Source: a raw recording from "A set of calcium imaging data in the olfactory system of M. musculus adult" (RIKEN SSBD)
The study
In vivo two-photon GCaMP imaging of sensory neuron cell bodies, their axon terminals in olfactory bulb glomeruli, and mitral/tufted cells. The collection was made to compare activity during nasal airflow and during odors at several dilutions.

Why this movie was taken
It is one benzaldehyde trial (1:100; odor and dilution inferred from the label 'Bz100') in a living, tracheotomized mouse. GCaMP3 reports calcium in mitral/tufted cells, inferred to be dendrites in glomeruli. Artificial sniffing is inferred at one cycle per 0.6 s. Exposure lasts 12 s; stimulus times were not recorded, and onset at about 55 s (about 7 s into the movie) is only inferred from other trials. Both panels show the same 417 x 24 µm strip. Top: fluorescence, fixed contrast. Bottom: dF/F against the mean of 48-53 s, blurred by 4 µm: black no change, red to yellow to white increasing, blue to cyan decreasing. The 267 frames, 0.105 s apart, each average 3 scans and cover 48.0-75.9 s of an 81 s recording. No motion or bleaching correction, so shifts or drift can mimic signal; the narrow strip shows little of the tissue.

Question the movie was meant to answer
Does mitral/tufted cell calcium change around the odor exposure, and if so where, when and in which direction?

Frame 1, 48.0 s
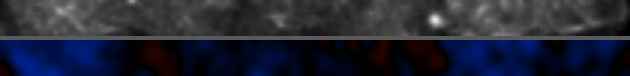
Mitral and tufted cells, the output neurons of the olfactory bulb, are at rest here apart from small calcium fluctuations. Each usually sends one apical dendrite into a single glomerulus, where it branches into a tuft that receives glutamate from sensory axons sharing one odorant receptor. Excitation and spikes spreading into the tuft open calcium routes (NMDA receptors, voltage-gated channels), and GCaMP3 reports the rise with a lag of some tenths of a second. Periglomerular and other interneurons can push the same tufts the opposite way, so odor may raise calcium in one glomerulus and lower it in another.

The tracheotomy separates breathing from nasal airflow, so artificial sniffs deliver the air, which in other work can itself excite some sensory neurons. Benzaldehyde will test what odor adds to that drive.

In this frame GCaMP3 fills a fine, fibrous neuropil, probably dendrites of several neighbouring glomeruli, plus one compact bright spot that could be a small soma or a thick process seen end-on. Calcium signal sits slightly below the baseline mean in broad patches at both ends of the strip and slightly above it in a few small ones. Because this moment belongs to the baseline itself, these differences probably reflect sniff phase, spontaneous activity, noise or slight drift rather than odor.

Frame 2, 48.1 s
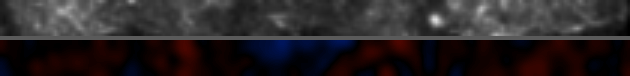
The tufts are still in their pre-odor resting state, and the calcium signal is only fluctuating around its baseline mean. Within one 0.1 s step, the broad patches at both ends of the strip go from about 10% below the mean to roughly at or just above it, while a patch of neuropil near the middle stays slightly below.

A sniff-driven burst of sensory input could start a rise this quickly, because calcium enters tufts within milliseconds of excitation and GCaMP3 begins to brighten within about 0.1 s. One step cannot show whether the ends follow the 0.6 s sniff cycle; a repeat at that interval would support it. The middle patch is only a few percent low, so photon noise or a weak local fluctuation could explain it. The compact bright spot, which should be sensitive to focus, keeps its brightness, so a focus shift from pulse or tissue movement is a poorer explanation for the ends than calcium. No odor response can be read from this.

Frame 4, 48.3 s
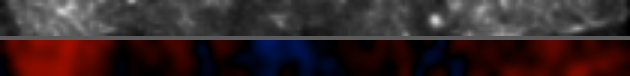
Mitral/tufted dendrites in one probable glomerulus, the dense fibrous patch at the end farther from the compact bright spot, are now becoming active together. GCaMP3 signal there climbs from near its baseline mean to clearly above it, mostly within the first 0.1 s, then fills out the patch and stops near its edge. The far end beyond the spot rises more weakly, while the middle stays slightly below the mean; that persistence makes photon noise alone a less likely cause of the dip.

The fibres keep their places and the spot barely changes, so calcium entry now explains the rise better than tissue movement, though a small focus change remains possible. Because odor is not expected until about 55 s, a sniff of air probably drives it, with spontaneous bursting as the alternative. In other work, external tufted cells, gap junctions and glutamate spillover synchronise dendrites within a glomerulus, which would fit this bounded rise. A repeat every 0.6 s would favour sniffing.

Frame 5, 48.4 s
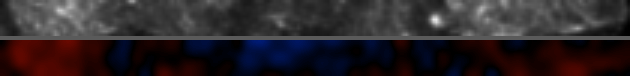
The probable glomerulus at the end farther from the bright spot is already losing its calcium signal: GCaMP3 stays above its baseline mean there, but falls from about 24% to 13% above it within 0.1 s, most clearly on the side facing the middle of the strip. If the rise was a sniff-driven burst, excitation has ended, and pumps and exchangers are now clearing calcium from the tufts, perhaps helped by periglomerular inhibition that limits further entry.

The drop is brisk but not too fast for the reporter; in beating heart cells GCaMP3 transients decay in roughly 0.2 s (PMC4630588). The far end beyond the spot also weakens, and the below-mean area in the middle widens, so much of the strip dims together. A sniff reaching many receptor types at once would do this. The compact bright spot, which a focus change should dim, holds its brightness, so shared input explains the change better than movement, although a small focus shift cannot be fully excluded. A renewed rise at about 48.8-48.9 s would support sniff locking.

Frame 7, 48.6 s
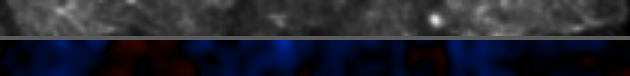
The mitral/tufted tufts at both ends have finished their brief calcium rise and are back in a trough. GCaMP3 in the probable glomerulus farther from the bright spot drops to about its baseline mean within 0.1 s, then settles slightly below it. The far end beyond the spot falls below the mean in the first step and stays low, and the middle remains low.

Both ends were also slightly low at 48.0 s, so the tissue has returned to a similar state after about one sniff period. That fits sniff-driven excitation followed by calcium clearance, but one cycle is not proof. A below-mean value need not mean inhibition, because the baseline averages peaks and troughs.

The fall from peak takes about 0.3 s, within reach of GCaMP3 after a short burst. Cyclic tissue movement is the weaker explanation, because the bright spot neither shifts nor dims with the cycle. Neuropil bordering the glomerulus farther from the spot stays weakly above the mean, perhaps dendrites with different timing.

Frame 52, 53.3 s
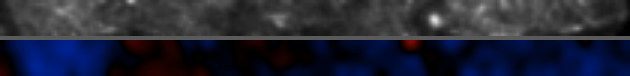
The mitral/tufted tufts are still in their pre-odor state, but their small calcium fluctuations now prove rhythmic. The probable glomerulus farther from the bright spot has peaked eight more times since 48.6 s, from about 48.8 to 53.0 s, with a mean interval of 0.60 s. That matches the artificial sniff, so airflow most likely drives these dendrites before any odor arrives. Their swings, about 11% either side of the mean, neither grow nor build up, so calcium is largely cleared between sniffs. The latest trough at 53.3-53.5 s is deeper than that at 48.6 s, but one low point is not evidence of inhibition.

The region beyond the spot keeps the same rhythm at about 7%, some 0.05 s later on average. Different input timing could cause that lag. The fibres hold their places and the compact spot does not follow the cycle, so breathing-related movement is unlikely to make it.

The middle neuropil also follows the sniff weakly. It rose once, at 49.5-49.6 s, to about 20% above its mean while both ends stayed near theirs, probably a spontaneous local burst. Its earlier dip was therefore not a lasting feature.

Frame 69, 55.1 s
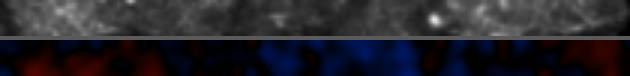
The mitral/tufted tufts show no clear odor response yet, although 55.1 s falls just after the inferred onset; the sniff rhythm continues. In the probable glomerulus farther from the bright spot, calcium signal peaks at 54.2-54.3 s, recovers only weakly near 54.8 s, sinks to about 17% below its mean at 55.0 s, then rises to slightly above it within 0.1 s. That level is no larger than pre-odor peaks, so it could be ordinary airflow-driven excitation; a first odor-driven input would have to persist or grow over later sniffs.

The timing fits sniff locking. Counting 0.6 s cycles from 54.8 s predicts a peak near 55.4 s, and a rise starting at 55.0-55.1 s would be its rising limb, perhaps about 0.1 s early.

The end beyond the spot climbs from a low at 54.6 s to around or just above its mean by 55.0 s, while the first glomerulus falls. Separate sensory inputs, or noise on a weak cycle, could explain this better than a uniform focus shift. The middle was near its mean at 54.3 s and lower afterward, a swing too small and brief to establish inhibition.

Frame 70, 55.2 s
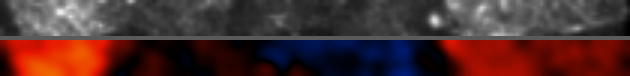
Mitral/tufted tufts in two separate glomerular regions now fire up together, probably as the first odor-laden sniff reaches the nose. Within 0.1 s, GCaMP3 in the probable glomerulus farther from the bright spot jumps from barely above its mean to the strongest rise noted so far. The neuropil beyond the spot also rises, most strongly near the spot and less toward the far end, perhaps a second, weaker glomerulus. The 55.1 s rise, which I judged ordinary, now looks like the leading edge of this response.

Benzaldehyde probably activates several receptor types, whose axons release glutamate onto their own tufts in the same sniff; external tufted cells may amplify this. Sharp borders, fibres holding their places and a nearly unchanged spot favour calcium entry over movement. The middle stays below its mean, but was already low, so odor-evoked inhibition is not shown. Repeats on later sniffs would distinguish odor from a large spontaneous burst.

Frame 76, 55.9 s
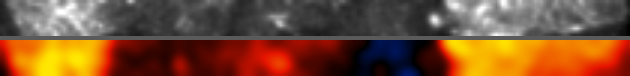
Mitral/tufted tufts in both glomerular regions now show a second burst on top of the first, as expected if each sniff delivers benzaldehyde. GCaMP3 reaches a first peak of about 80% above baseline at 55.5 s, sags to about 55% at 55.7 s, then climbs to about 100% by 55.9 s. The second rise starts about 0.6 s after the first, one sniff, and the trough stays well above the baseline mean, so calcium probably accumulates because it is not cleared before the next input. This makes a lone spontaneous burst less likely. The region beyond the spot catches up with the first, so calling it weaker was premature.

A small branched process in the middle joins late, rising from 55.4 s, peaking at 55.6-55.7 s, about 0.2 s after the glomeruli, and fading as both ends surge again. Its different timing argues against a common focus shift; later or weaker sensory input, or a relay through local circuits, could explain it. Neuropil between it and the spot stays slightly below the mean, as before the odor, so inhibition remains unproven.

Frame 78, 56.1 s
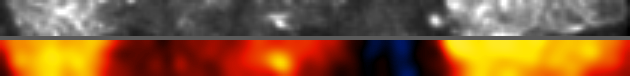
The mitral/tufted tufts are cresting in their second odor-period burst, and the small branched process in the middle again follows late. Calcium signal in the first glomerular region peaks at 56.0 s and slips by 56.1 s, while the region beyond the spot climbs and then holds.

The middle process keeps rising through both steps, and by 56.1 s the increase extends tens of micrometres into neuropil toward the spot, too far for the 4 µm blur alone. This repeats its lag of a few tenths of a second on the first burst, so the delay probably belongs to the circuit: slower receptor input, or excitation relayed through local cells. Out-of-focus dendrites could contribute to the spread.

The fibres hold their places, favouring calcium entry over movement. Neuropil between the process and the spot remains slightly below its mean without deepening as its neighbours surge, so odor-evoked inhibition is still not shown.

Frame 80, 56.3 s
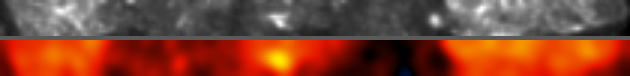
The mitral/tufted tufts in both glomerular regions are now between bursts: sniff-driven excitation has probably waned, and calcium clearance outpaces entry. GCaMP3 falls in both regions at each step from 56.1 to 56.3 s yet stays well above the baseline mean, so the next input should again land on residual calcium.

Neuropil between the two regions moves the opposite way. The branched process strengthens by 56.2 s and then holds. A small spot of neuropil between it and the first glomerulus, weak at 56.1 s, also brightens, and the below-mean zone beside the process shrinks almost to nothing. A shared late rise suggests that this tissue receives slower sensory input or excitation relayed from active glomeruli. Because signal here grows while the glomeruli dim, slower clearance alone cannot explain the lag, and a uniform brightness change is unlikely.

The disappearing low zone further weakens the case for sustained odor-evoked inhibition, although brief inhibition now lifting remains possible.

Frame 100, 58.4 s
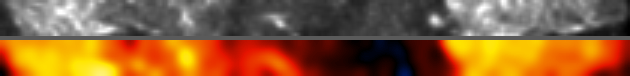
Dendrites next to the first glomerular region have now joined the odor response, and they stay active between sniffs. Calcium signal across this sharply bounded patch, about 75 µm wide, climbs in sniff-sized steps: about 33% above baseline at 56.3 s, 77% at 57.0 s and 124% by 57.6 s. It then swings between about 95% and 125%, strongest in a process inside it and along the glomerulus's edge. Its size and borders suggest another glomerulus whose input is weaker or slower, so calcium builds over several sniffs. Because neighbouring fibres hold their places, recruitment is likelier than a focus change.

Both early glomeruli still burst with each sniff, from a peak at 57.8-57.9 s through a trough at 58.2 s to a renewed rise by 58.4 s. The recruited neuropil is brightest near their trough, offset by roughly half a cycle. Mitral cells depolarize later than tufted cells in anesthetized mice (PMC7378796), a possible cause, although their odor timing overlaps broadly elsewhere (PMC6597857).

The branched process still lags by about 0.2 s. It reached its earlier height again at 57.3 s, then begins to weaken. The faint low zone near the bright spot is mostly at or above its mean, so sustained inhibition remains unsupported.

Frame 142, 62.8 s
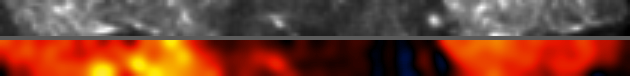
Seven or more seconds into the inferred exposure, the tissue's response has shifted: the two early glomeruli are weakening while the late-recruited neuropil beside the first one holds its level or grows slightly. GCaMP3 in both glomeruli now peaks at about 60-80% above baseline at 62.6-62.7 s, against 90-110% at 58.4 s, and falls to 20-35% in the trough at 62.4 s. They still follow the sniff with similar swings, so input continues on a sinking floor. Receptor adaptation, GABAergic feedback onto sensory terminals, or stronger periglomerular inhibition could each explain this; habituation to longer odor pulses was mainly peripheral in other work (PMC4585128). Bleaching or failing odor delivery would not readily spare their neighbour.

That neighbour is strongest at 62.3-62.4 s, just as the glomeruli bottom out, and stays high afterward, confirming its offset timing. A compact process at the first glomerulus's edge also stays active through the trough and shares that timing, so it probably belongs to the late territory.

The branched process keeps its sniff rhythm but has lost more than half its height. The low zone near the bright spot, above its mean around 57-59 s, is now about 5-9% below it from 62.4 to 62.7 s, a small, possibly inhibitory drop that needs to persist to count.

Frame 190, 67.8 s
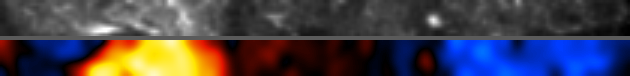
Around the inferred end of the odor (about 67 s), the two early glomeruli lose their excitation, while the late-recruited neuropil surges. Both glomeruli still burst at 66.9 s. Then GCaMP3 in the region beyond the bright spot falls at every step from 67.2 to 67.8 s, from weakly above its mean to 35-39% below it. No sniff burst interrupts this full-cycle decline, so effective sensory drive has probably lapsed. The first glomerulus follows more weakly, reaching its mean and dipping below it in patches.

The broad undershoot is the strongest sign of suppression. Lingering GABAergic inhibition, post-burst hyperpolarization, or adapted receptors that no longer respond to airflow could each lower activity beneath the sniff-driven baseline. Bleaching is too slow for this drop, and the neighbouring spot is steady, so a focus change is unlikely.

The recruited neuropil climbs from about 90% above baseline at 66.9 s to 173% at 67.6 s, above its earlier peaks, so slow clearance cannot explain it. Its input may outlast its neighbours', or their inhibition of it may have lifted. The branched process still rises weakly near 67.6 s.

Neuropil just on the middle side of the spot has stayed about 10-15% below its mean since about 63.5 s, and starts to recover as the glomeruli fall. That persistence now supports a modest inhibition there during late exposure.

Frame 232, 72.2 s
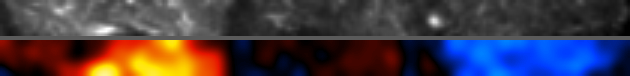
The tissue is recovering unevenly, about 5 s after the inferred odor end. The first glomerulus is back around its pre-odor level: GCaMP3 rises slightly above the mean at 71.7 s, dips by 71.9 s and rises again by 72.1-72.3 s. Across the cycles since 67.8 s this rhythm has the 0.60 s sniff period at about two thirds of its pre-odor size, so airflow still reaches the nose and still drives these dendrites.

The region beyond the bright spot reached its lowest point, about half its pre-odor brightness, around 69-70 s, and stays 40-48% below its mean with almost no rhythm. Persistent suppression, or adapted receptors that no longer respond to airflow, fits better than brief post-burst hyperpolarization. A local focus change is unlikely beside a stable spot.

The late-recruited neuropil held about 150-175% above baseline until about 69 s and has since dimmed to about 100%, becoming patchier. GCaMP3 should have decayed by now, so these dendrites are probably still driven, by lingering odorant or prolonged local excitation. Their sniff rhythm persists at a smaller size, but now trails the first glomerulus by only 0.15-0.2 s instead of about half a cycle, so their timing depends on the odor state. The branched process is near baseline, its large late bursts gone, and the low zone beside the spot has returned to around its mean.

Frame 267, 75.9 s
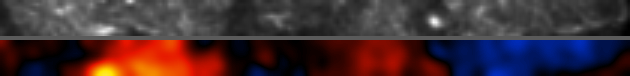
The glomerular region beyond the bright spot is coming out of its post-odor suppression, and its rhythm is back. GCaMP3 there, about 45% below its mean at 72.2 s, rises gradually over successive sniffs, peaks near baseline at 75.5 s and sinks to 15-20% below by 75.8-75.9 s. Because level and rhythm return together, sensory input has probably regained strength, as receptors recover from adaptation or GABAergic inhibition of their terminals wears off. This reversal rules out bleaching as the main cause of the undershoot, and the unchanged spot next to it makes a focus change unlikely.

The first glomerulus keeps its sniff rhythm around its mean. The recovering region trails it by about 0.2 s, compared with about 0.05 s before odor, so the returning response is slower. Neuropil just on the middle side of the spot now peaks about 25% above its mean in step with the first glomerulus, so it is airflow-driven activity, perhaps a weak rebound, rather than drift alone.

The late-recruited dendrites dim further, to about 55-60% above baseline, with a steep fall in the last 0.4 s, strongest still in the compact edge process. Their excitation is fading, probably with lingering odorant or prolonged local firing. Benzaldehyde thus leaves different aftereffects in neighbouring territories: persistent excitation here, reversible suppression there.

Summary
Mitral and tufted cells receive glutamate from sensory axons in glomeruli, while local interneurons restrain them; GCaMP3 reports the resulting calcium. Until about 55 s the dendrites fluctuated weakly with a 0.60 s period, so airflow almost certainly drove them. At 55.1-55.2 s two glomerular regions at opposite ends fired up together, and by 55.9 s a second burst landed on residual calcium. A branched process between them followed each burst by about 0.2 s.

A bounded patch beside the first glomerulus, probably another glomerulus, joined in sniff-sized steps between 56.3 and 57.6 s, then oscillated about half a cycle out of step with its neighbours. By 62.8 s the early glomeruli had weakened, though they still burst with each sniff until 66.9 s.

Then the late patch climbed to its highest calcium by 67.6 s, keeping a smaller sniff rhythm, and decayed unevenly to the end. Meanwhile the region beyond the bright spot fell to about half its pre-odor brightness by 69-70 s, then recovered gradually, peaking near its mean at 75.5 s. The first glomerulus was back near its mean by 67.8 s.

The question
The movie answers where, when and in which direction calcium changes; the link to odor rests on inferred timing. Calcium rises to about double baseline in both end regions from 55.1-55.2 s and more slowly beside the first glomerulus. It falls far below baseline beyond the spot after about 67.3 s. The abrupt changes near 55 and 67 s are about 12 s apart, matching the exposure. Neuropil on the middle side of the spot sat 10-15% below its mean from about 63.5 to 67.5 s and recovered as the glomeruli shut off, modest evidence for inhibition late in exposure. Three sibling benzaldehyde trials of the same field repeat all these changes, so they are not chance events. Slow drift reached about 1 µm, too little to explain them. Without an air-only or other-odor control, benzaldehyde specificity is not established.

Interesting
1. The late patch reaches its highest calcium after 67.1 s, just as its neighbours fall silent. Rhythmic inhibition driven by those glomeruli may have lifted, or sensory input may have become more continuous. The surge is clear; the cause is a guess. Imaging sensory terminals alongside these dendrites, with and without local GABA blockers, would separate these.

2. Odor splits the timing of territories that nearly share one sniff phase in air. During exposure the late patch peaks about half a cycle from the first glomerulus and the branched process 0.2 s behind it; afterward the late patch trails by only 0.15-0.2 s. Receptor sensitivity, mitral versus tufted timing, or relayed excitation could cause this. I am confident of the offsets, less of their source, and the late patch's pre-odor rhythm is weak. Faster imaging of identified cells across odor dilutions and sniff rates would test it.

3. Only the region beyond the spot shows a deep, lasting, reversible undershoot after odor. Its rhythm returns with its level, 0.2 s behind the first glomerulus instead of 0.05 s. Receptor adaptation or presynaptic inhibition could silence its airflow response; habituation to 30 s odor pulses was mainly peripheral in other work (PMC4585128). It recurs in sibling trials while the adjacent spot is steady, so it is probably biological. Terminal imaging and a calcium-insensitive reference label would help.

